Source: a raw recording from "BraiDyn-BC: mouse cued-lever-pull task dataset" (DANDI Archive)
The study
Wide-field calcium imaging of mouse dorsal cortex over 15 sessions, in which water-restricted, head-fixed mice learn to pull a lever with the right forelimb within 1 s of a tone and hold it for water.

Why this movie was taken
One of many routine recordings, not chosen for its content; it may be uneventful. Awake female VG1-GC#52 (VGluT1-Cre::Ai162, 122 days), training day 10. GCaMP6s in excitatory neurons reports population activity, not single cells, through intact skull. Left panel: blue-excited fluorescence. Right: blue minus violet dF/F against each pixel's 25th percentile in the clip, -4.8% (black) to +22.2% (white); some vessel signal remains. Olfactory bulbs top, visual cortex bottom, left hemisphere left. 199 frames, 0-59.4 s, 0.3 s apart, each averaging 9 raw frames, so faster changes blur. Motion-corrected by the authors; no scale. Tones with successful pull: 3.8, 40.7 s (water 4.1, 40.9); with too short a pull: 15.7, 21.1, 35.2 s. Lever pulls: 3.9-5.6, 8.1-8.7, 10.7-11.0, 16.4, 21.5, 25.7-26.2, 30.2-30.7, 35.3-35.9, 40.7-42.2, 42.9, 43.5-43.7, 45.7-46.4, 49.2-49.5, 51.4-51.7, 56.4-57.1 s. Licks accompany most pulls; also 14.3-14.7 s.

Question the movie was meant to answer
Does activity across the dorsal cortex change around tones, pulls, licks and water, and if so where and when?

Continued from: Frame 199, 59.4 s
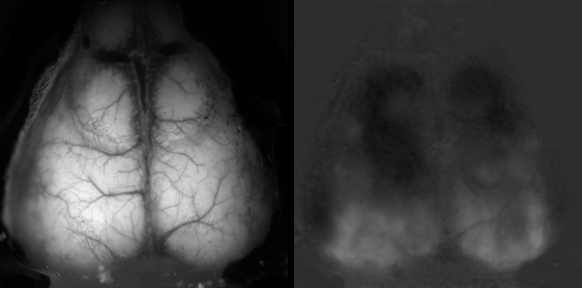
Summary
Excitatory neurons of the dorsal cortex pool motor drive, body feedback, vision and arousal, and GCaMP6s reports their summed calcium with a lag. Over the minute, the network alternated between lulls, in some of which retrosplenial and medial frontal cortex rose over depressed limb and trunk cortex (2.1-2.4, 24.9, 39.3 s), and broad bilateral action states around pulls. On average over 13 pulls, frontal motor cortex peaked about 0.6 s after pull onset and limb and trunk somatosensory cortex about 1.2 s after it, often after release; in every pull the frontal peak came first. Limb and trunk activity followed whole-body movement on the load sensor (correlation 0.76 over 2 s bins; frontal 0.61, visual 0.40, retrosplenial 0.13), so touch, proprioceptive and postural input probably dominate it. It was strongest at 42.6-42.9 s, with continued licking and the largest body movement. The olfactory bulbs stayed flat during pulls and typically rose 1.5-2 s after onset, perhaps with sniffing. Visual cortex kept its own timing, with abrupt flares (0.6, 19.2, 32.4, 51.6, 59.1 s) and deep troughs between. Despite right-paw pulling, most responses were bilateral, so whole-body movement and arousal probably contributed. Residual blood or motion signal may have exaggerated some extremes, especially around midline vessels.

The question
This movie answers partly. Activity clearly changes around pulls: frontal cortex (about 5% on average) and then limb and trunk cortex (about 14%) rise bilaterally, more than at randomly shifted times. Uncued pulls suffice, so tone and water are unnecessary. Strength varies: the 51.4 s pull was followed by only 6-8% in the limb and trunk cores, against over 20% after the second reward. The 15.7 s tone evoked no obvious broad rise by 16.5 s; other tones lie too close to pulls. Frontal cortex had risen before water could act at 4.1 s, yet it also flared at 2.7 and 38.7-39.3 s with no logged event. Licking without a logged pull coincided with a somatosensory surge at 14.7 s, but only once and with body movement. Two rewards and 0.3 s averaging preclude firm conclusions about cue or reward.

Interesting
First, visual cortex ignited bilaterally within one sample at 0.6, 19.2, 32.4 and 59.1 s with no logged event, and retrosplenial cortex often rose with it or just after. Three flares came about 2 s after pulling or licking ended, but other releases had none, and the same mouse shows such flares in a rest recording. Blinks, eye movements or spontaneous volleys could explain them. I am confident in the events, not in any link to movement ending. Eye video, darkness and many aligned releases would test it.

Second, the olfactory bulbs usually strengthened as frontal cortex eased after pulls (27.0, 31.2, 57.3-57.6 s), an order that also appears in two other recordings, one from this mouse and one from another. Sniffing for expected water could explain it, with moderate confidence; bulb motion or blood signal could contribute, and the apparent left bias is partly damping of the dimmer right bulb. Respiration recording, odour control and reward omission would test this.

Third, raised midline cortex over depressed limb and trunk cortex preceded five or six of 13 pulls, cued or not, within 2 s, against 25-30% of arbitrary moments. It recurs, but this clip cannot show that it predicts pulling. In another lever-pull study, motor cortex was inhibited from about 5 s before self-initiated pulls (PMC9671502), so preparation remains possible beside quiet waiting. Comparing lulls with and without later pulls, using body video and better haemodynamic correction, would test this.

